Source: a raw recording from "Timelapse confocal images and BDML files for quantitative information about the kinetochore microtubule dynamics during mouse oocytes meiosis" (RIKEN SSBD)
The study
The authors film live mouse oocytes in meiosis I to examine how the kinase Aurora B/C and the phosphatase PP2A-B56 regulate the attachment of kinetochores to microtubules.

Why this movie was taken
It is one of a series made in an experiment with the Aurora B/C inhibitor AZD1152, to follow kinetochores and chromosomes in individual oocytes. The archive labels the whole series as treated, but untreated controls may be mixed in, so this oocyte's treatment is unconfirmed; dose and time of addition are unknown. Green is mEGFP-CENP-C (kinetochores); red is H2B-mCherry (chromosomes). Microtubules are not labelled, so attachments cannot be seen directly. Each frame is a maximum confocal projection of 17 planes 1 µm apart, so depth is lost. The field is 30 µm wide (0.059 µm per pixel), not the whole oocyte. There are 151 consecutive time points; the interval and real times are unknown. File order was reversed so that the movie plays forwards (inferred). The field appears to be re-centred during imaging: sudden whole-field shifts are probably not chromosome movement, and chromosomes can leave the imaged volume. Five segments are joined, with fixed contrast and no registration or bleaching correction; faint speckle is noise.

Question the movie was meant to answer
How do the chromosomes and their kinetochores change in arrangement and position over the recorded part of meiosis I?

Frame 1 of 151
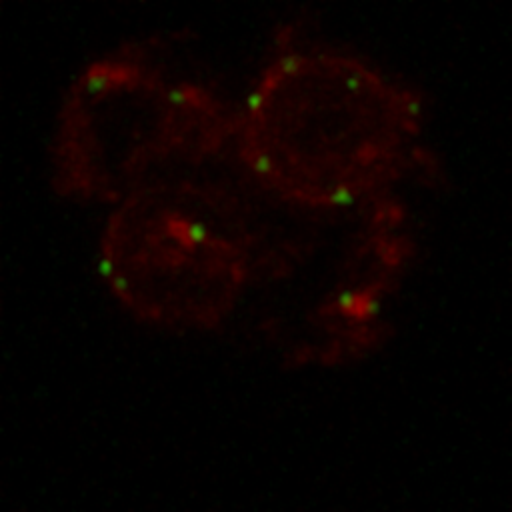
The mouse oocyte still appears to be in prophase I, its chromatin decondensed inside the nucleus (germinal vesicle) before the spindle forms. H2B lies in faint strands and shells around dark round bodies, the largest about 9 µm across and probably nucleoli, with a few denser patches where chromatin is more compact. CENP-C, which marks kinetochores at centromeres, forms only about 13 foci, mostly on these shells or beside dense patches. A mouse oocyte has 20 bivalents (paired homologues held by crossovers), each with two pairs of sister kinetochores, so 40 pairs are expected. Centromeres are therefore probably clustered, as is known around nucleoli in these oocytes, though some may lie outside the imaged depth.

Normally, after the nuclear envelope breaks down, chromosomes condense, microtubules capture kinetochores, and bivalents align with homologous kinetochores facing opposite poles. At anaphase I homologues separate while sisters stay together. Aurora B/C destabilises incorrect attachments by phosphorylating kinetochore proteins; PP2A-B56 opposes it, letting correct ones stabilise. AZD1152 tests this balance, but whether this oocyte received it is unknown. Attachment must be inferred from kinetochore arrangement and movement, and at this stage there are probably no spindle attachments to correct.

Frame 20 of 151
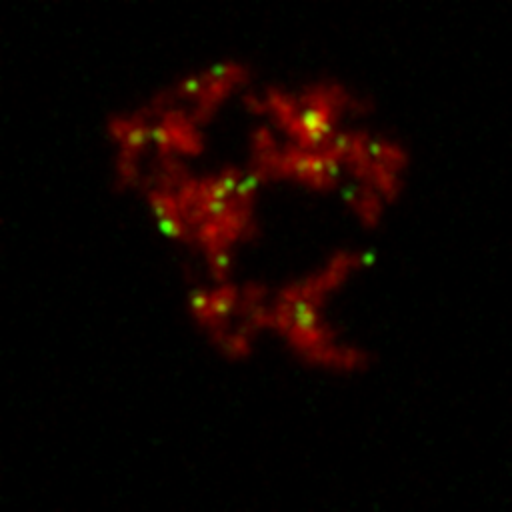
The oocyte has left prophase arrest and entered meiosis I: its chromatin has condensed into chromosomes and the nucleoli have apparently dispersed. Until about frame 14 the nucleus only rearranges slowly, with its chromatin shells intact. By frame 17 chromatin thickens into strands and the bright CENP-C foci give way to groups of smaller, dimmer ones, which suggests clustered centromeres coming apart rather than new kinetochores, supporting the earlier reading. By frame 20 the shells are gone and bright, dense H2B masses occupy a territory narrowed from about 23 to 17 µm, with roughly 26 resolvable CENP-C foci, still fewer than 40 because some overlap.

Rising Cdk1 activity, known to drive condensation and nucleolar disassembly, is the probable cause. Nuclear envelope breakdown probably falls within frames 14–20, though the envelope is unlabelled. Kinetochores still lie scattered along irregular chromatin around empty gaps, with no plate or common axis, so any microtubule contacts have not yet organised the bivalents.

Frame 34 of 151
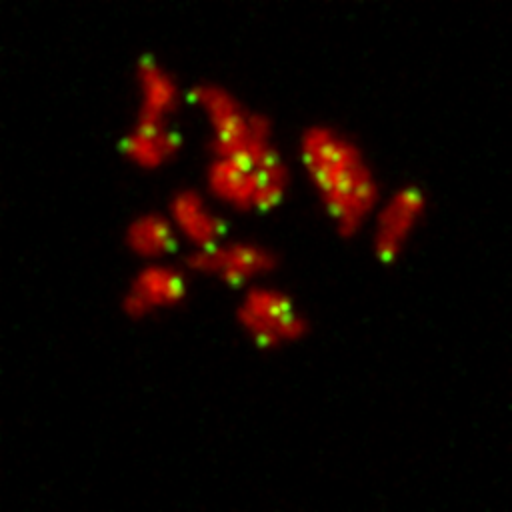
The oocyte is resolving its condensed chromatin into separate, compact bivalents, the early prometaphase I stage before alignment. At the edge of the group, one bivalent with a CENP-C focus at each end shortens from about 7 µm at frame 25 to under 4 µm by frame 29, then changes little; tilt could account for some of this. Condensin-driven compaction is the probable cause. By frame 34 blunt, dense H2B bodies stand apart with about 33 resolvable CENP-C foci, though two larger masses still hold several bivalents.

The kinetochores now often sit at chromosome tips, as expected for telocentric mouse chromosomes. From frames 27–32, many face the gaps inside the group, and several left-hand bivalents still show foci on their inward side. Early microtubules growing among the chromosomes are probably drawing kinetochores inward, but projection could contribute. The bivalents share no axis or plate, and the group remains about 17 µm across, so this arrangement shows neither stable bi-orientation nor an inhibitor effect.

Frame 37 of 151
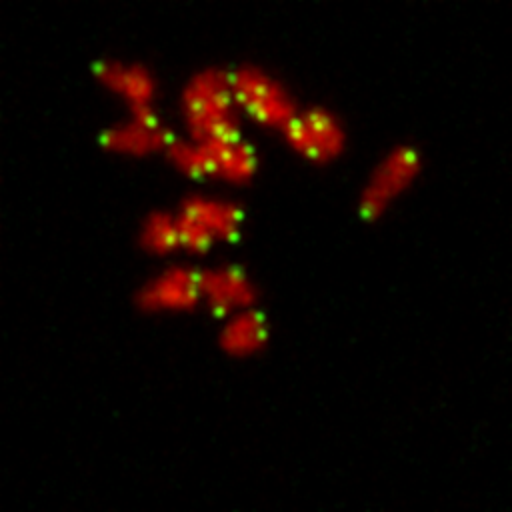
The bivalents are separating further and spreading around an empty space, probably occupied by the microtubule ball known to form in early prometaphase I mouse oocytes. The lowest H2B body splits into two bivalents, and the large mass beside the isolated bivalent parts into two linked bodies. About 38 CENP-C foci are now resolvable, close to the 40 expected, so most kinetochores counted as missing earlier were overlapping.

The gap between the isolated bivalent and the lowest one widens from roughly 9 to 12 µm as neighbours move in different directions, so this is more than re-centring. Several bivalents on the left and below carry two foci on the side facing the space, as if kinetochores are drawn toward microtubules while arms are pushed outward. The lowest bivalent's foci lie only about 1 µm apart on one side, which argues against stretched bi-orientation, although projection can hide separation in depth. The isolated bivalent, with foci at opposite ends, stays about 4 µm long. No plate has formed.

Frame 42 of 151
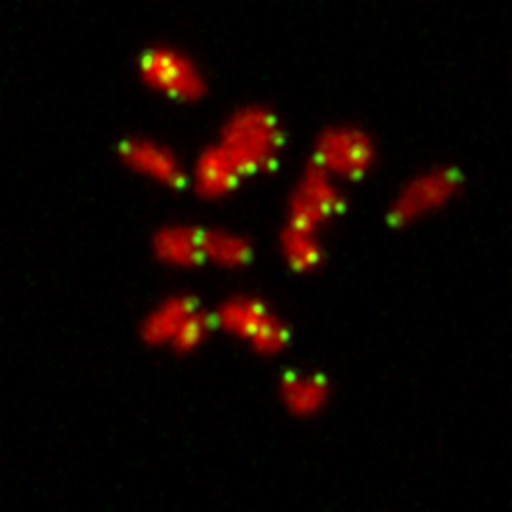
The oocyte continues to individualise its bivalents, dispersing them outward from the crowded centre rather than aligning them. The central mass breaks up: an upper body, probably two overlapping bivalents, pulls clear by frame 40. By frame 41 lower bodies have moved off it, toward the isolated bivalent. The group lengthens from about 17 to 22 µm, while resolvable CENP-C foci stay near 38, so no kinetochores have been lost.

In mouse oocytes, bivalents are known to move out over the growing microtubule ball, and that probably drives this spreading. Some now overlie the earlier empty space; in a projection they could lie on the ball's near or far surface.

The lowest bivalent turns so that its two foci still face the group, and their spacing grows from about 1.0 to 1.8 µm. Rotation could explain that as well as tension. The isolated bivalent stays near 4.3 µm, and the upper-left rod varies between about 3 and 4.5 µm without sustained stretch, so stable bi-orientation remains unsupported.

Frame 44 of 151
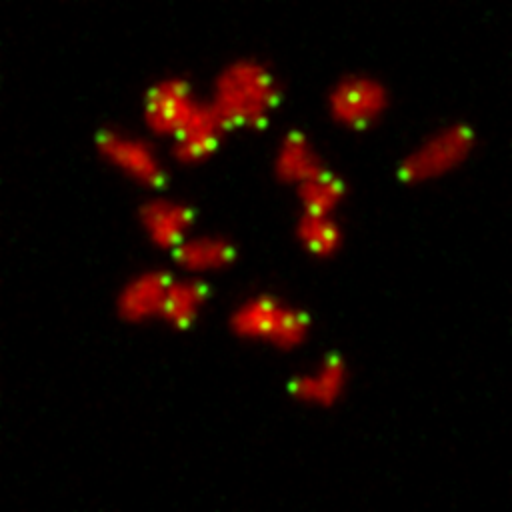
The bivalents are rearranging into a ring around the growing microtubule ball, rather than simply scattering outward. The upper central mass moves away from the lower bivalents while the upper-left cluster, previously detached, closes in and meets it. The round body on the right breaks from the chain below. The empty centre widens from about 8 to 11 µm, yet the group still spans only 20–22 µm. In other mouse oocytes such a ring (the "prometaphase belt") precedes bi-orientation. About 39 of 40 expected CENP-C foci are resolvable, many on the inner face of the upper mass, consistent with kinetochores held on microtubules.

The lowest bivalent opens from a compact body into a bent V, its kinetochores parting steadily from 1.8 to 2.4 to 2.9 µm with chromatin trailing behind. This favours pulling in different directions over the rotation suggested earlier, though tilt may contribute. The isolated bivalent holds at 4.4 µm, so stretching is local and stable bi-orientation unproven.

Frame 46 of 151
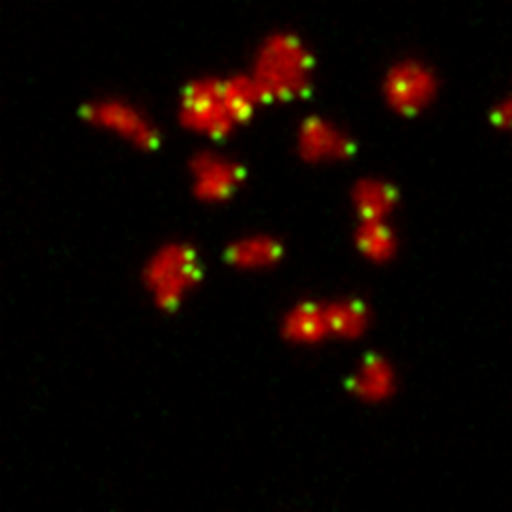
The bivalents keep spreading outward over the probable microtubule ball, and the ring loosens into separate units. The group widens from about 21 to 24 to at least 25 µm, with the isolated bivalent now partly outside the field. Whole-field re-centring cannot explain this, since neighbours part: the compact left-hand bivalent moves about 3 µm away from the short rod below it, and the upper bivalent of the right-hand chain breaks free. About 38 CENP-C foci remain resolvable, with one probably lost at the field edge.

The lowest bivalent folds back from its open V, its kinetochores closing from 2.9 to 2.7 to 1.9 µm. Its earlier stretch was therefore not held; weak or unstable attachment could explain this, as could tilt. In the lower-left pair, most kinetochores now face the ring's interior, consistent with contact along microtubules. Other bivalents hold roughly constant kinetochore spacing without a common axis, so stable bi-orientation still has no support, and an inhibitor effect cannot be judged.

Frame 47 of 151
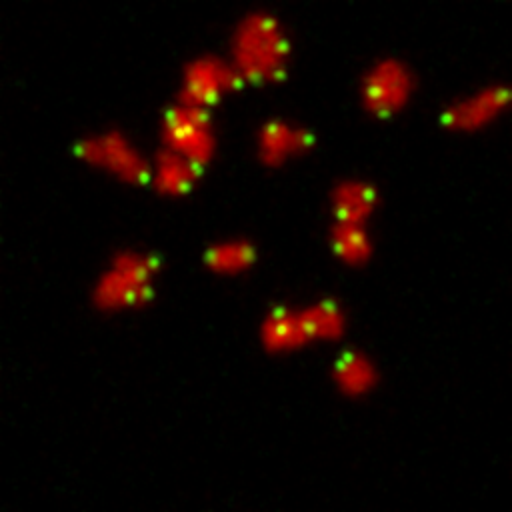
The bivalents are now reshuffling around the probable microtubule ball rather than simply spreading. Most share a shift of about 1.4 µm (re-centring), but neighbours also move against one another. The crowded left-hand cluster peels away from the upper mass and meets the compact bivalent below, forming a curved chain. The upper-left rod moves about 2 µm toward this chain, and the isolated bivalent moves about 1.5 µm inward, so outward spreading is not uniform. About 39 CENP-C foci are resolvable, confirming that the missing one lay outside the field.

The lowest bivalent's kinetochores close further, from 1.9 to 0.6 µm, both facing the group with the chromatin behind. Both may now be drawn the same way along microtubules, or the bivalent may have tilted. Spacing also falls in the short rod (2.7 to 2.1 µm) and the isolated bivalent (4.4 to about 3.5 µm), by relaxation or tilt. With no shared axis, sustained bi-oriented tension remains unsupported.

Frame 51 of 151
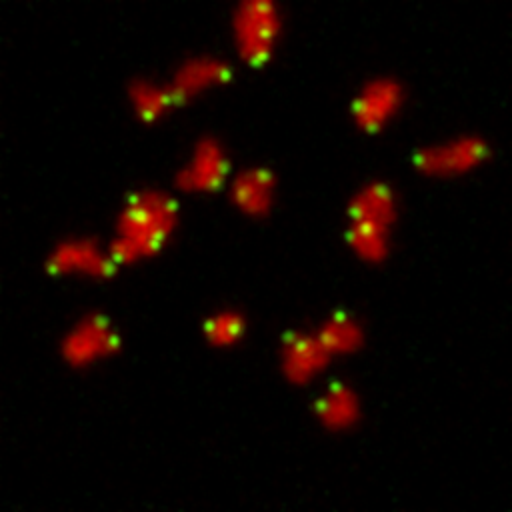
The bivalents are still being carried around the probable microtubule ball and swapping neighbours, so their contacts look temporary. The curved chain on the left breaks: its upper pair stays near the upper mass while the rest travels toward the lower left, opening a gap of several micrometres. The lower-left pair splits by frame 49, and one member then joins the left-hand cluster by frame 51. Bivalents on the right move much less, so re-centring cannot explain this. About 39 CENP-C foci remain resolvable.

In the separated upper-left pair, one bivalent's kinetochores part steadily from about 1.8 to 3.1 µm, consistent with opposing pulls, though its foci overlapped a neighbour's at first. The lowest bivalent reopens from 0.6 to 1.4 µm, so its spacing fluctuates. The left rod shortens from 4.1 to 3.3 µm and bows, while the short rod goes from 2.2 to 1.4 µm, probably partly by tilting. With no common axis or plate, this remains prometaphase I, and stable bi-orientation is unproven.

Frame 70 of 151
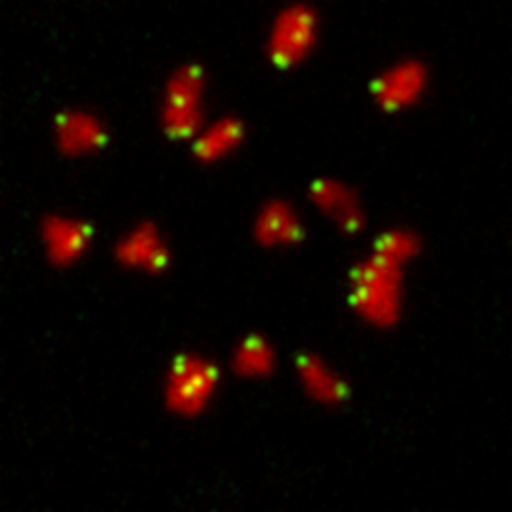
The bivalents keep migrating around the probable microtubule ball without congressing, but a few now keep their kinetochores at opposite ends. The group no longer widens, spanning about 22–25 µm, with roughly 37 CENP-C foci resolvable. A compact left-hand cluster sheds one bivalent by frame 54, then moves together about 7 µm toward the bottom relative to the central bivalent, so not all contacts are temporary as suggested earlier. The lower-right trio merges, then splits by frame 64. The isolated bivalent passes across the right-hand group and ends nearer the centre.

The shed bivalent keeps its kinetochores about 2–3 µm apart through frame 70, and the rod near the upper-left pair holds about 2.3–2.7 µm from frame 61. The short rod instead swings repeatedly: about 2.8 µm at frame 55, 0.8 µm by frames 59–61, 2.2 µm at frame 63, 0.7 µm at frame 64 and 2.9–3.0 µm by frames 69–70. It had already been fully extended, so its late lengthening is another swing, by tumbling or transient pulls, rather than new tension. Opposing pulls, probably still forming, could explain the steadier pair, as could tilt. Most other kinetochores face inward, and no plate exists, so these are only candidates for bi-orientation.

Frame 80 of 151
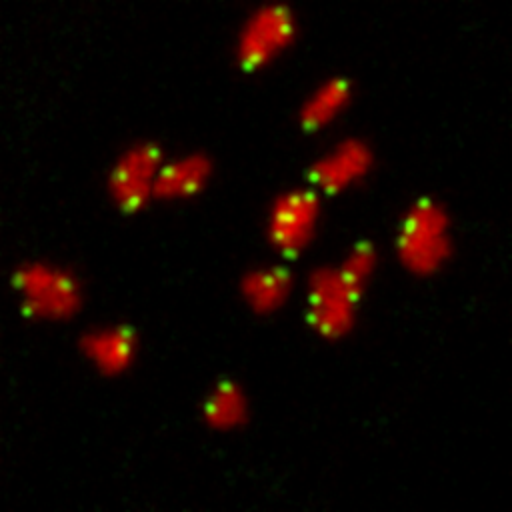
The bivalents are still being transported in prometaphase I. A compact group that had gathered at the bottom climbs past the central bivalent, more than 10 µm relative to it, mostly between frames 72 and 78, and stays packed. Left-hand bivalents meanwhile move downward, so rotation of the microtubule ball may contribute alongside motor-driven sliding. One left-hand bivalent disappears from the imaged depth by frame 72 and apparently returns by frame 78, overlapping the shed bivalent.

The formerly isolated bivalent is now the best bi-orientation candidate: its kinetochores stay at opposite ends, 2.5–3.1 µm apart, while its axis turns about 80°. The shed bivalent also holds roughly 2.3–2.8 µm, less certainly once overlapped. However, the rod near the upper-left pair falls from 2.2 to 1.6 µm and the short rod fluctuates between 2.0 and 3.1 µm, weakening those earlier candidates. The topmost pair's foci now sit at opposite ends, nearly parallel to the isolated bivalent, but elsewhere orientations differ and no plate exists.

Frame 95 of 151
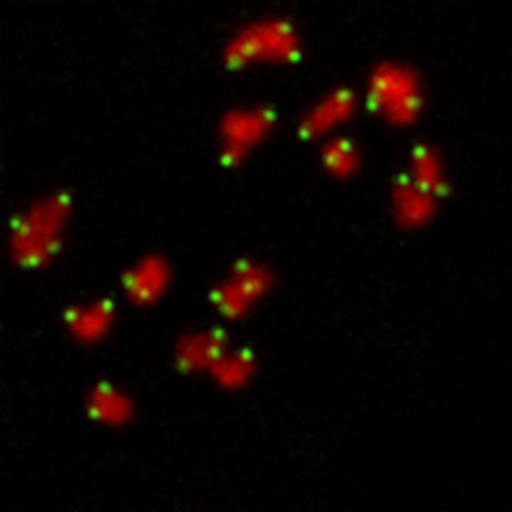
The oocyte remains in prometaphase I, but more of its bivalents now seem to carry opposing pulls. The crowded central group that earlier moved as a unit gains neighbours until frame 87, then comes apart into individual bivalents by frame 93, so its cohesion was temporary. By frame 95 the bivalents form two loose groups about 6–7 µm apart. This is not anaphase: about 38 CENP-C foci remain, and isolated bivalents still carry two each.

One bivalent travels from the left-hand side to the inner edge of the upper group and stretches steadily on the way, from about 2.1 µm at frame 83 to 3.6 µm, its kinetochores at opposite ends. The formerly isolated bivalent first extends to about 3.7 µm at frames 81–83, dips to about 1.9 µm at frame 90, probably by tilting, then recovers to 3.2 µm. Their axes are nearly parallel, which could mean a bipolar spindle is emerging. However, several lower-left bivalents still show both foci on one side, and no plate exists, so bi-orientation remains partial at best and an inhibitor effect cannot be judged.

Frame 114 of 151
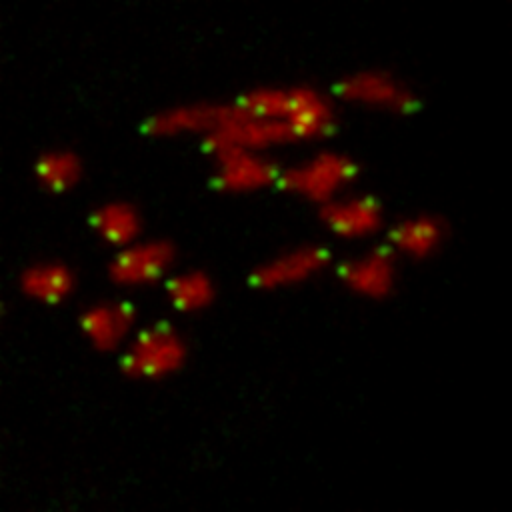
The oocyte is now putting some bivalents under strong opposing pulls, the clearest evidence so far for bi-orientation and an emerging bipolar spindle. In the upper group, one bivalent reaches a kinetochore spacing of about 6.2 µm at frame 105 and 7.3 µm by frame 111; a neighbour goes from 4.8 to 5.4 µm. Their H2B thins and dims between the end CENP-C foci, as expected when the same chromatin is drawn out. Projection can only shorten true spacing, so tilt cannot create this stretch. At frame 114 overlap hides which ends pair up.

The stretched axes are nearly parallel, and rods at upper right and below centre measure 4.3–4.4 µm. Left-hand bivalents instead stay compact, many with foci only 1–1.7 µm apart facing the middle of their cluster, perhaps held toward one forming pole. About 38 foci remain, without a plate or anaphase. Strong tension beside uncorrected orientations could fit Aurora B/C inhibition, but also ordinary asynchronous bi-orientation.

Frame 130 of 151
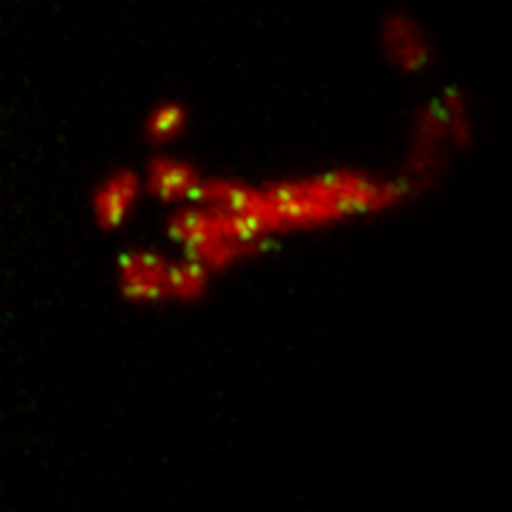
The oocyte abruptly draws many of its bivalents out along one spindle axis, without dividing them into two sets, while others stay near the axis's ends. From frame 114 to 123 kinetochore spacing falls together across several bivalents: the rod below centre goes from about 4.3 to 3.0 µm by frame 119, and the upper group's span from over 5 to about 4 µm. Resolvable CENP-C foci also drop from about 40 to 32 and H2B signal by about a quarter, so a spindle tipping toward the viewer is probably carrying some chromosomes out of the imaged depth.

Between frames 123 and 125 the largest mass lengthens from about 10 to 17 µm as H2B recovers and dim, probably deeper bodies appear beyond its far end. The lowest rod then stretches from about 4.6 to 6 µm by frame 127, its H2B still continuous between its end foci, so these homologues remain joined under strong opposing pulls. Tipping back into view with refocusing could explain much of this. Forces of anaphase I onset are the alternative: sibling oocytes elongate as suddenly at anaphase. From frame 127 more CENP-C foci lie in doublets under 0.75 µm, as if sister kinetochores were becoming resolved, though crowding contributes.

By frame 130 the rods merge, and compact bodies with closely spaced foci sit beyond the left end, perhaps held near one pole. Siblings formed plates well before this stage, so the persistent misalignment fits Aurora B/C inhibition without proving it.

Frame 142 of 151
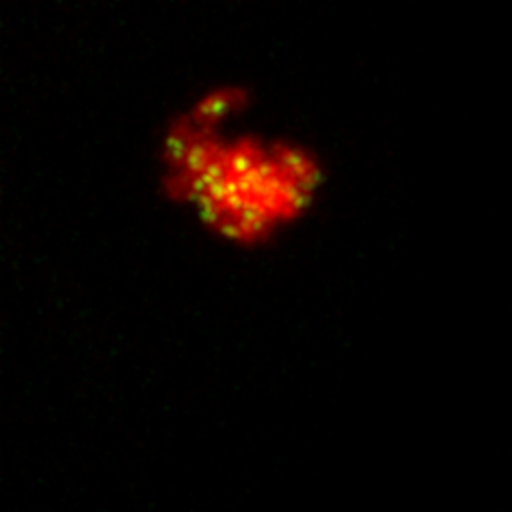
The oocyte's drawn-out chromosome group recoils into one compact mass instead of separating into two sets. It shortens from about 22 to 18 µm by frame 134, then faster to 14 µm by frame 138 and about 10 µm by frame 140. First the dim bivalents trailing beyond the far end swing round and come in against the bundle; then the compact bodies at the other end, including the bivalent with foci less than 1 µm apart, close up or make contact.

The spindle is probably tipping end-on, since the parallel rods give way to CENP-C foci scattered across the face of a rounded cluster and H2B signal in the projection falls by about a quarter, as overlapping chromosomes would produce. The outlying bodies joining the mass also suggest real gathering, by late congression, spindle shortening, or an attempted anaphase I springing back. The last is plausible because mouse oocytes with disrupted Aurora B/C begin to extrude a polar body, fail cytokinesis and retract it, a phenotype likened to that of AZD1152 (PMC3937256). The cell outline is not imaged, so this remains a guess, and projection cannot separate the possibilities. About 35 foci are resolvable, fewer because of crowding. No division is visible, separation along the viewing axis would be hidden, and Aurora B/C inhibition cannot be inferred from this alone.

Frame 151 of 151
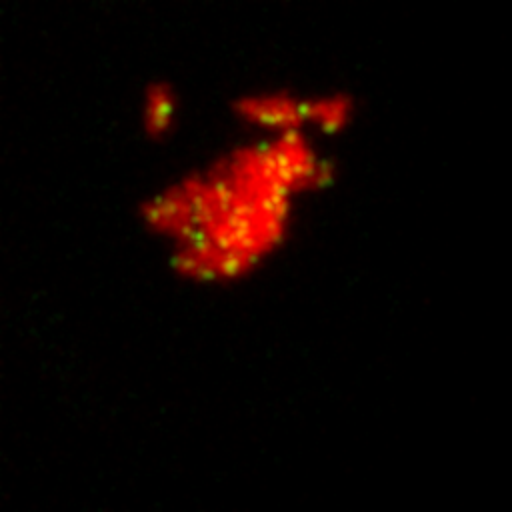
The oocyte does not keep its chromosomes in one compact group: a few bodies come free while most stay massed together. The body beside the mass separates by frame 145 and ends about 3 µm clear, its two CENP-C foci only about 0.7–0.9 µm apart. Two more bodies lift off the upper end between frames 148 and 149. The core lengthens from about 9 to 11 µm, and H2B signal recovers by about half. A spindle turning back from end-on would explain much of this, so the last interval's gathering was probably exaggerated by overlap, though real expulsion of poorly attached chromosomes could contribute.

The elongated mass, with foci along both edges, could be an oblique metaphase plate, but crowding hides which kinetochores pair. Resolvable foci rise from about 35 to 46–49 by frames 150–151, more than the 40 expected while each sister pair shows as one spot. Some sister kinetochores may therefore be coming apart, as is plausible after an attempted anaphase I, though uneven foci in the crowd could be overcounted. The detached body is probably the compact bivalent followed earlier: its H2B has not shrunk, so it shows no sign of having split into homologues.

The recording ends with no two matching sets, whereas three sibling oocytes reached anaphase I before theirs ended. Persistent misalignment and failure to divide fit impaired Aurora B/C function, but cannot establish AZD1152 treatment.

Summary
The oocyte leaves prophase arrest and converts dispersed chromatin into bivalents that its microtubules must capture and orient. Real times are unknown. At frame 1, H2B surrounds probable nucleoli and CENP-C marks about 13 foci, probably clustered centromeres. Chromatin condenses over frames 14–20, when nuclear envelope breakdown probably occurs. Bivalents then separate; about 38 of 40 expected kinetochore foci are resolvable by frame 37.

Over frames 37–95, the bivalents spread into a loose ring, probably around a microtubule ball, and exchange neighbours. Kinetochore spacing fluctuates, though some bivalents increasingly hold kinetochores at opposite ends, as expected under opposing microtubule pulls. Strong stretching at frames 105–111 suggests a bipolar spindle. After the group foreshortens and some chromosomes leave the imaged depth, it lengthens abruptly over frames 123–125 into a parallel bundle, then recoils into one mass by about frame 140. Spindle tipping explains part of this; an attempted anaphase I that failed is the main alternative. By frame 151 most chromosomes remain massed, with several bodies outside and no demonstrable division. Three sibling oocytes formed plates and divided, so this one behaves differently. That fits impaired Aurora B/C function, but treatment is unconfirmed.

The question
The movie answers the question partly. Kinetochores go from clusters (frame 1) to separate foci (frames 37–42), many facing the ring's interior. Bivalents spread and reshuffle (frames 42–80), and some then orient with kinetochores at opposite ends (frames 80–95). Frames 105–130 show strong stretch and a shared axis, the best evidence for bi-orientation, while other bivalents stay compact near the ends. Frames 130–142 show recoil and gathering with incomplete alignment, but tipping and crowding hide kinetochore pairing. Frame 151 shows neither a clear plate nor two matching sets, whereas three siblings reach anaphase I at about frames 146–149. Without labelled microtubules, a cell outline or known treatments, neither attachment correctness nor an Aurora B/C effect can be established.

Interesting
1. The lowest bivalent opens from about 1.0 to 2.9 µm between kinetochores (frames 37–44), then closes to 0.6 µm by frame 47. This could reflect transient pulls before spindle bipolarity. Confidence is moderate because tilt contributes. Three-dimensional tracking with labelled microtubules would test it.

2. Bivalents in the upper group reach about 5.4–7.3 µm (frames 105–114), with thinned H2B, while left-hand bivalents keep foci 1–1.7 µm apart. Siblings that divided also reach 6–7.5 µm, so the stretch alone is not abnormal; the lasting mix of stretched and compact bivalents is more telling. Stabilised wrong attachments might explain it. Confidence is high for uneven spacing, moderate for pairing in the crowded group and low for the cause. Controls, AZD1152 washout and cold-stable microtubule staining would help.

3. The chromosomes lengthen within about two frames (123–125), as fast as siblings at anaphase, then recoil by frame 140. More foci lie in close doublets from frame 127, and 46–49 are resolvable by frames 150–151, above the 40 expected. This could be anaphase I attempted without separating homologues, as would fit the failed cytokinesis reported when Aurora B/C is disrupted (PMC3937256), or a tilting spindle with crowded foci. If sibling frames are equally spaced, it comes early: about 105 frames after condensation, against about 140. Confidence is low to moderate. Securin or cyclin B reporters, the cell outline and chromosome spreads would distinguish these.

